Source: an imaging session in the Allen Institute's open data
# Motor cortex idles in slow waves while a mouse waits for one neuron to fire

A thirsty mouse could bring a water spout to its mouth by activating one chosen neuron in its motor cortex. It succeeded on 79 of 89 trials, which looks like command of that cell. The surrounding circuit suggests something less prompt and less selective. During the seconds when the neuron was needed, the imaged cells were usually idling, their fluorescence rising and falling together about once every one and a half seconds. The start tone did not interrupt this rhythm. At an unpredictable moment the circuit switched state: the waves faded as the chosen neuron burst along with a familiar group of partners, and the spout arrived.

This is one session in one mouse, with 21 hand-picked cells. It shows how a cortical circuit can meet the demands of a brain-computer interface using activity patterns it already has, with no clear improvement along the way.

## The circuit and the task

The cells were excitatory neurons in upper layer 2/3 of primary motor cortex, 125 micrometres deep, in a male mouse four and a half months old. Neurons in this layer excite one another, receive input from the thalamus and other cortical areas, and feed the deeper neurons that carry motor commands. They expressed the calcium indicator GCaMP6s, which brightens when a cell fires and dims over about a second. A two-photon microscope imaged them 19 times a second, for nearly four minutes of rest and then twenty minutes of the task.

One cell, the conditioned neuron, controlled the spout. Each trial began with the spout withdrawn and a tone. While the cell's brightness exceeded a threshold, the spout stepped closer, faster the brighter the cell, and nine steps within ten seconds brought it into position. A lick then released water. The next trial could not start until the cell had fallen quiet. The rig's control pulses followed the cell's fluorescence by about 50 milliseconds throughout the session, which confirms both the cell's identity and the timing.

In a study of this task, mice typically improved within tens of trials, and the conditioned neuron increased its activity more than most of its neighbours (Daie and colleagues, 2026, preprint). How much practice this mouse had is not recorded. Its session also had an unusual feature: a photostimulation protocol scheduled one to five seconds of blue light after every trial. The mouse had received an unnamed virus seven weeks earlier, so the light may have been meant to act on neurons directly. The records do not say whether a lamp was connected or where it pointed, and no light leaked detectably into the signals.

Below, brightness is given as a percentage above each cell's baseline. The spout's threshold lay at about 50%. The conditioned neuron counts as active, or bursting, above 120%.

## 1. The waiting circuit carries a slow, shared wave

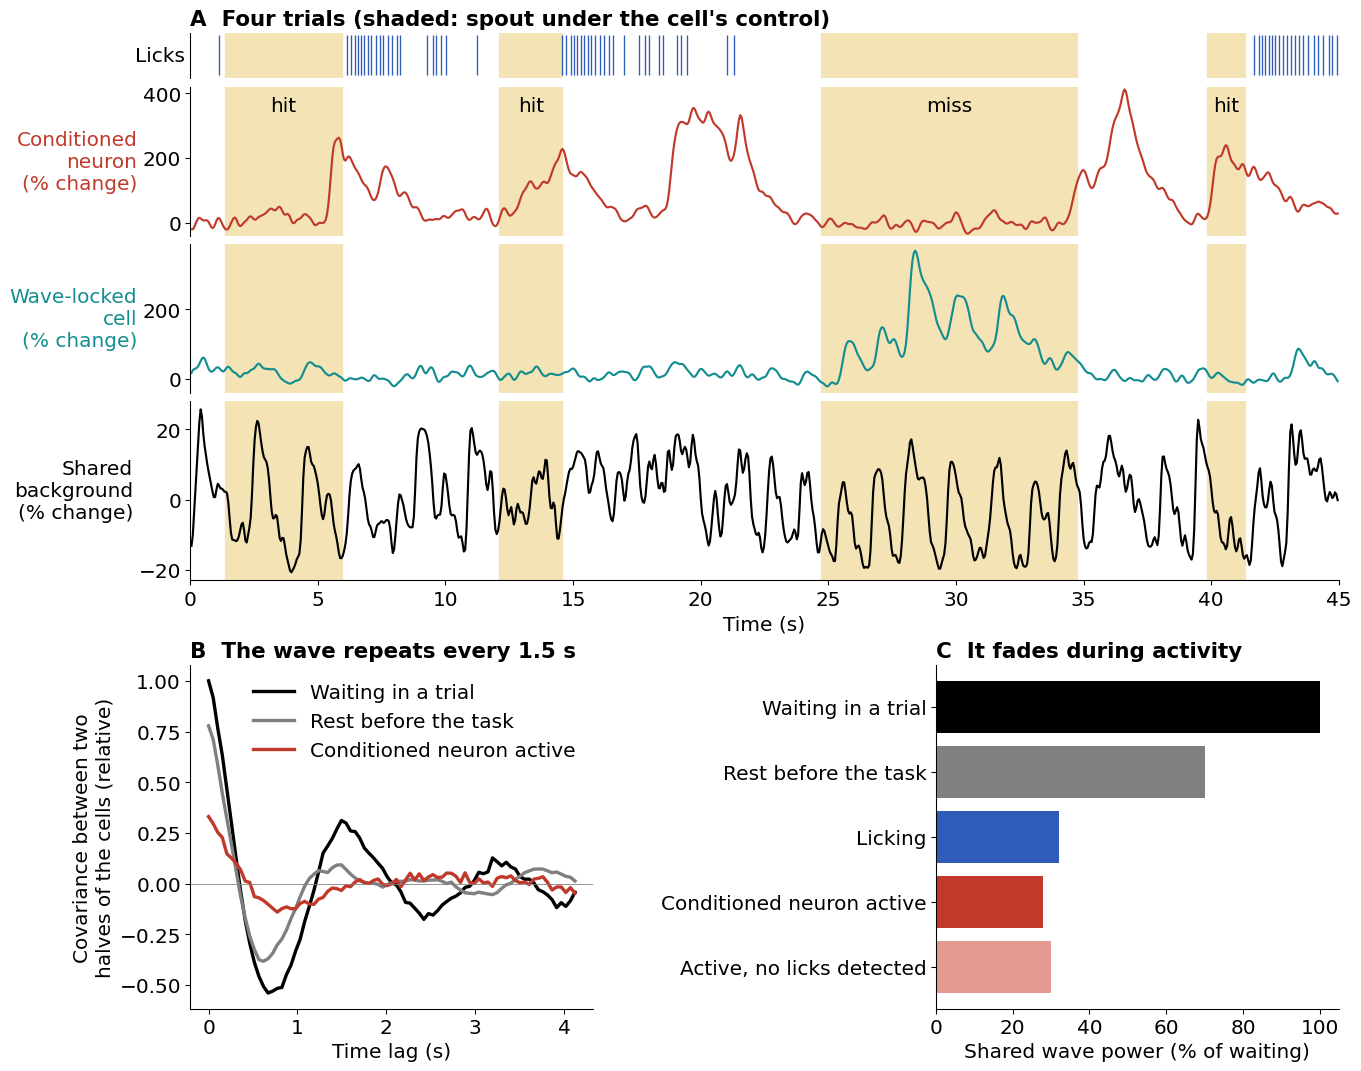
While the mouse waited and the conditioned neuron was quiet, a regular ripple ran beneath the signals of all 21 cells. The black trace in the figure shows this shared background, taken from whichever cells were not firing at the time. Crests came a median of 1.4 seconds apart, with half of the intervals between 1.2 and 1.7 seconds, and each lasted about 0.6 seconds. From trough to crest, the typical cell brightened by 23% of its baseline (range 9 to 33%). Two separate halves of the population reported nearly the same wave, with a correlation of 0.78.

The wave was present at rest, before the task began, at 70% of its waiting power and with less regular timing. It was as strong in the last third of the session as in the first, so it did not creep in as the mouse tired. It was also about equally strong in the waits that ended in success and those that ended in failure.

Brain movement is an unlikely cause. Every cell brightened at the crests, whereas displacement should brighten some and dim others. The brain moved little during waits, typically about 0.2 micrometres, and its coarsely sampled position was barely related to the wave. Most tellingly, two cells fired in time with the crests, as described below.

The wave probably comes mainly from the neuropil, the mesh of axons and dendrites around each cell body, and so reflects synchronous activity in many unseen neurons. In anaesthetised mice, neuropil calcium closely follows slow electrical oscillations (Tort-Colet and colleagues, 2023). In awake mice, large slow fluctuations are a known mark of quiet wakefulness (Poulet and Crochet, 2019). The rhythm here is slow for a waking animal, although the sluggish indicator would hide faster components.

There is a less benign possibility. Some related mouse lines, one with the same indicator gene, produce brief epileptiform discharges, at roughly 0.1 to 0.5 per second (Steinmetz and colleagues, 2017). These waves were somewhat more frequent, about 0.7 per second, and formed a continuous oscillation. That weakly favours an ordinary idling rhythm, but only an electrical recording could settle the matter.

## 2. The conditioned neuron bursts when the wave gives way

When the conditioned neuron was active, the wave's power fell to 28% of its waiting level and its regular beat disappeared. The drop occurred in 48 of the 50 trials that contained enough of both states to compare. Large calcium signals were not simply masking the wave, because it shrank just as much in pairs of cells that stayed quiet in both states.

The change was wider than one neuron. Eighteen of the other 20 cells were brighter during the conditioned neuron's activity than during waiting, 14 of them reliably so. Most of that activity came between trials, but nine cells were also reliably raised during bursts within trials. Licking went with a similar loss of the wave, to 32%. Yet the wave also fell to 30% when the neuron was active and no licks were detected, so drinking was not required.

The start tone did not bring about this switch. Wave power was 69% of the waiting level in the two seconds before the tone and 74% in the two seconds after. The circuit did register the start of a trial: on about one trial in five, one cell responded sharply, beginning as the spout withdrew and just ahead of the tone.

Elsewhere in mouse cortex, slow fluctuations collapse when the animal starts to move, driven by thalamic input and by acetylcholine from the basal forebrain (Poulet and Crochet, 2019). A similar switch is the probable mechanism here. My guess is that the conditioned neuron fires with a body movement or a surge of arousal. Its activity was weakly related to brain displacement (correlation about 0.2), which fits, but limb, whisker and pupil measurements were not available.

## 3. One neuron belongs to the idling state

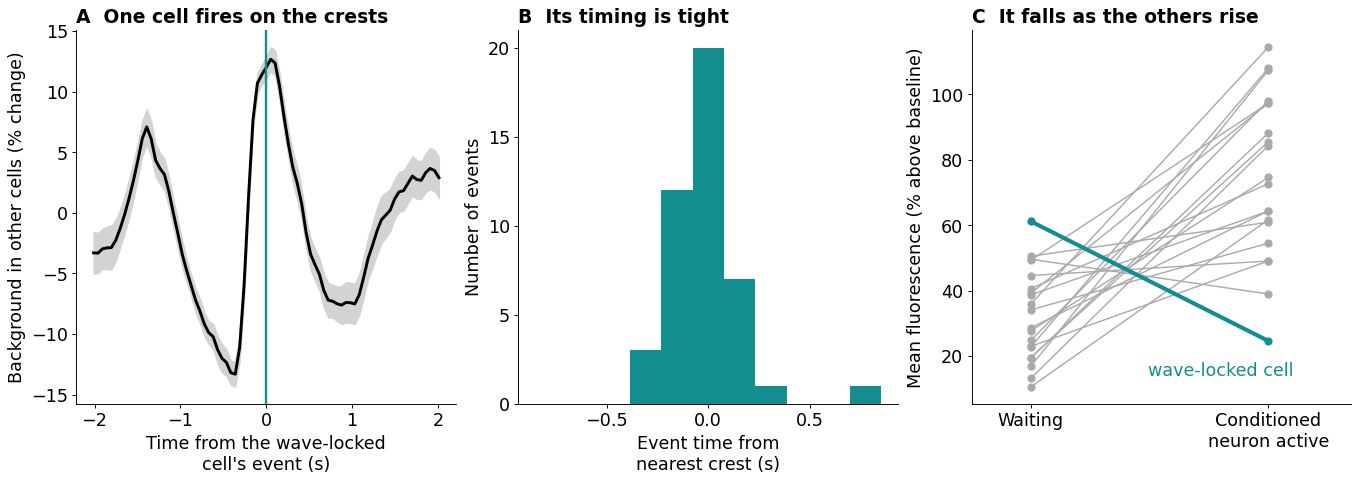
One cell behaved in the opposite way to the conditioned neuron. It averaged 61% above baseline during waiting and 25% while the conditioned neuron was active. It was the only one of the 20 to be reliably quieter in the active state.

This cell fired on the crests. Of its 44 large events during waits, 39 fell within 0.3 seconds of a crest measured in the other cells, although such moments made up only 40% of waiting time. It skipped most cycles, joining about one in four. Its events rose by a median of about 180%, roughly seven times the background ripple at that cell, so they cannot be the ripple itself. Its nine events during the earlier rest period favoured the same part of the cycle.

A second cell was also clearly locked, with 18 of 24 events near a crest. That cell also joined the conditioned neuron's bursts, so the two states do not use wholly separate sets of neurons. The remaining cells, taken together, had only a weak preference for one part of the cycle.

Each crest probably delivers a volley of shared excitation that leaves most cell bodies below threshold and carries a few over it. Why one cell then falls quiet in the active state is unknown. It may lose the synchronous input it depends on, or it may be inhibited.

The wave even reached the spout. About a quarter of all steps were taken while the conditioned neuron was near baseline, when noise and small fluctuations could still cross the threshold. These steps came twice as often near crests as near troughs, 0.87 against 0.40 per second. A small part of the supposedly single-neuron control signal therefore followed the shared rhythm.

## 4. Bursts come at a steady rate, and success does not get faster

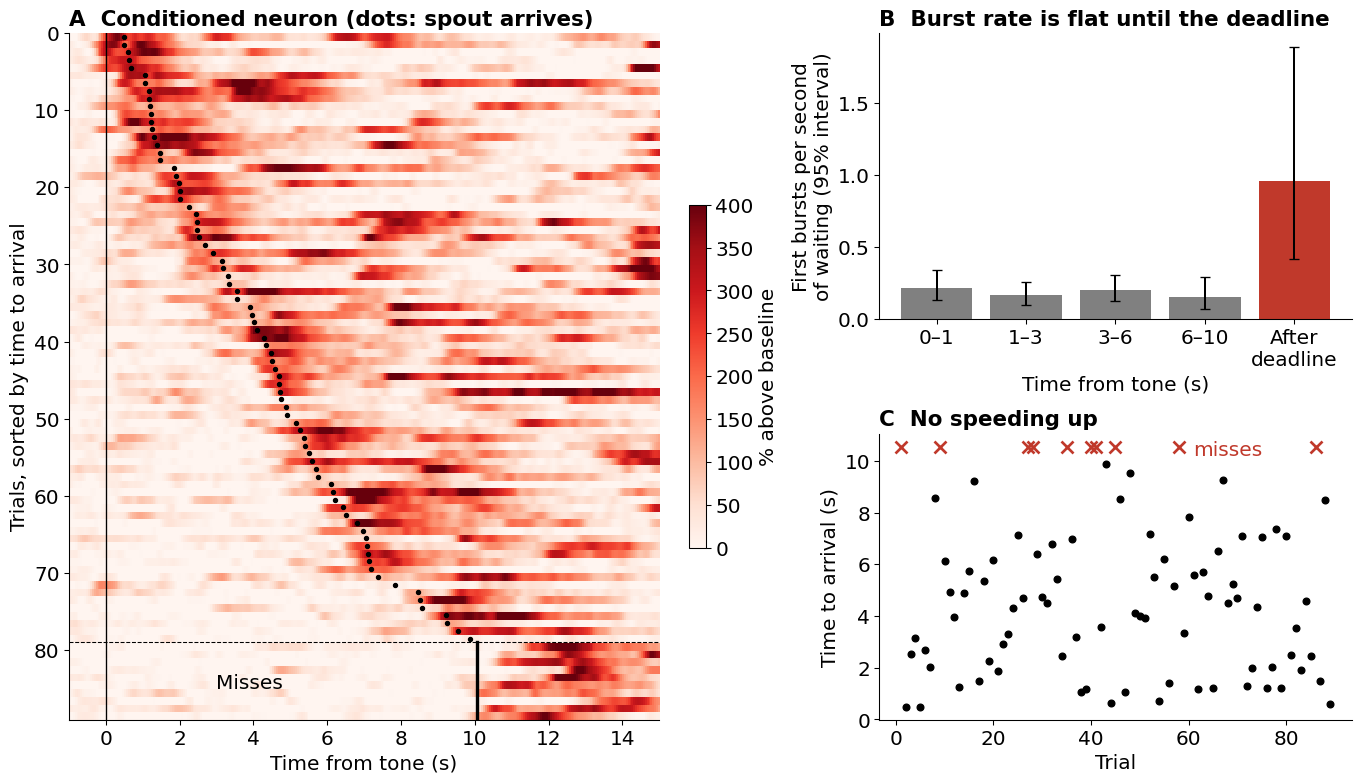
A neuron under prompt command should fire soon after the tone. This one was about equally likely to begin its first burst at any moment of the wait. The rate was 0.22 per second up to one second after the tone, then 0.16, 0.20 and 0.15 over successive stretches to the deadline. The small early excess was within chance. Once a burst began, the spout arrived a median of 0.8 seconds later.

The high score needed no timing. The neuron's task activity, shuffled in time and played through a model of the spout, won about 90% of trials, as the mouse did. Smaller fluctuations helped too: nine successes involved no full burst.

A steady rate need not mean indifference to the task. The quiet neuron began 0.19 bursts per second within trials, three times its resting rate. Between trials the rate was the same, but most of those bursts accompanied licking. Away from licking it was about 0.1, from too few bursts to be sure of a difference. An open trial may therefore raise the odds of a burst without setting its moment.

Successful trials took a median of 4.1, 4.1 and 4.4 seconds in the three thirds of the session. The neuron's activity in the second before reward showed no reliable growth (rank correlation with trial order 0.10). Two things hint at some improvement. Successes went from 26 of 30 and 25 of 30 to 28 of the last 29, a change that could be chance. The delay from spout arrival to the rewarded lick also shortened, from 0.33 to 0.17 seconds, a borderline trend.

The neuron was active for 27% of the task, against 10% at rest, and had already reached 24% in the first two minutes. Its resting activity would have won only about 35 to 45% of trials, or up to 60% allowing for its dimmer baseline then. Its gain was among the largest, but not unique. Nineteen of the 21 cells were brighter on average in the task, and two gained as much as the conditioned neuron or more.

The control periods filled 35% of the session but held only 13% of the neuron's above-threshold signal. The rules alone explain this, since trials start in silence and end early in a burst: the shuffled activity gave 12%.

Engagement and drinking probably raised activity across the circuit, although the scheduled light could have contributed. With eight of the first ten trials already rewarded, there may have been little pressure for the gradual, selective change seen in other sessions of this task.

## 5. The missing burst arrives just after the deadline

The ten failures held a surprise. In every one, the conditioned neuron was bursting within 3.3 seconds of the deadline, and in five within about 0.6 seconds. These bursts peaked at a median of 375%, at least as large as the 316% reached around successes.

Long silences must end eventually, but these ended too soon for the steady rate. In the eight failures with no earlier burst, the rate after the deadline was 0.96 per second, five times the 0.19 within trials (p about 0.0003). The sample is small and the pattern was noticed after the fact.

The whole state switch occurred, without any water. Wave power fell after all ten failures, on average from 103% to 29% of the waiting level. Seven other cells brightened reliably and the wave-locked cell dimmed. Reward is therefore not needed to produce the active state.

The trigger is uncertain. The scheduled blue light began exactly at the deadline, and could have roused the mouse or stimulated neurons directly. Against that, two of the bursts were already rising at the deadline, and the same scheduled light after successes produced no clear extra bursts, although the circuit was then already active. Alternatively, a mouse used to water within ten seconds may stir when it is overdue. This session cannot separate the two, and these bursts should not be taken as evidence of an error signal.

## 6. The neuron's partners were in place before the task

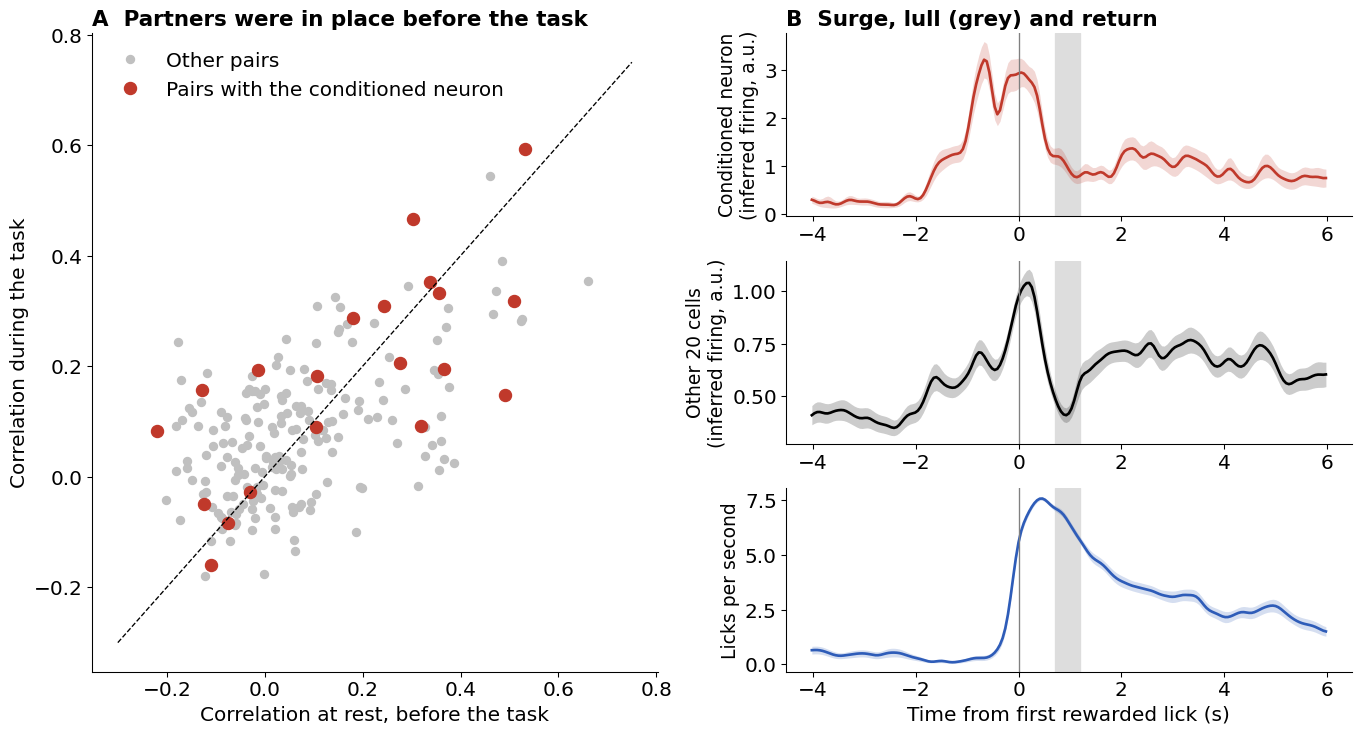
The conditioned neuron did not fire alone. With the shared background removed, its closest partner correlated with it at 0.59 during the task and 0.53 at rest, whereas the average pair correlated at less than 0.1. Their frame-to-frame noise was independent, so they were not one patch of image measured twice. Three partners fired within about 50 milliseconds of the conditioned neuron on average, too close for the imaging to establish a leader.

The task largely preserved these relationships. Across all 210 pairs, correlations at rest predicted those in the task at 0.58. Equally short pieces of the task predicted the remainder of it only somewhat better, at 0.55 to 0.77. For pairs that included the conditioned neuron, the match between rest and task was 0.72.

A weighted sum of the other 20 cells, fitted only at rest, tracked the conditioned neuron through the task with a correlation of 0.59, against 0.67 when fitted to other parts of the task. Their plain average already reached 0.48, so much of this reflects the circuit rising as a whole. The pattern of cells recruited by a burst during a trial also resembled the patterns for bursts between trials and for the ten bursts at rest (both about 0.7).

The neuron that drove the spout thus belonged to an existing ensemble, probably held together by common input, local excitatory connections or both. The rest period did not reveal everything, however. One cell never became active at rest yet was active for 13% of the task, responding strongly after reward.

## 7. Drinking brings a surge, a lull and a return

Around each reward the circuit passed through a repeatable series of phases, shown on the right of the last figure. In the second before the spout arrived, the conditioned neuron was joined by about a third of the other 20 cells. Around the first rewarded lick, twelve were reliably raised. The combined firing of all 20, inferred from the rises in calcium, reached about 2.5 times its level a few seconds earlier.

Then it collapsed. Between 0.7 and 1.2 seconds after that lick, firing in the other cells was back near its earlier level, and 20 of all 21 cells had dropped from the surge. The mouse was still licking 6.4 times a second. At two to four seconds, when licking had slowed to 3.1 a second, firing returned to 1.8 times the earlier level. Nine cells were reliably raised in this late phase, most of which had also joined the surge. The finer order of individual cells was only modestly repeatable between trials.

These neurons therefore do not simply report lick rate. They fire as drinking begins and again as it winds down. One plausible mechanism is that the first surge recruits local inhibition, which briefly suppresses the network. Another is that the cells follow adjustments of paw or posture that pause during steady licking, a rhythm the brainstem can sustain. The late phase overlaps the scheduled light, but starts about a second before it.

## What this circuit suggests

In this session, upper motor cortex alternated between a synchronous idling state, favoured by one recorded cell, and an active state that recruited most of the others. The conditioned neuron belonged firmly to the second. Reward depended mainly on whether the circuit entered that state within ten seconds, which it usually did.

Whether the mouse intended those transitions is unknown. A session with a higher threshold, or with the wave-locked cell in control of the spout, would test whether it can time them. Choosing that cell would pose an interesting problem, because the mouse might then do best by letting its motor cortex idle.

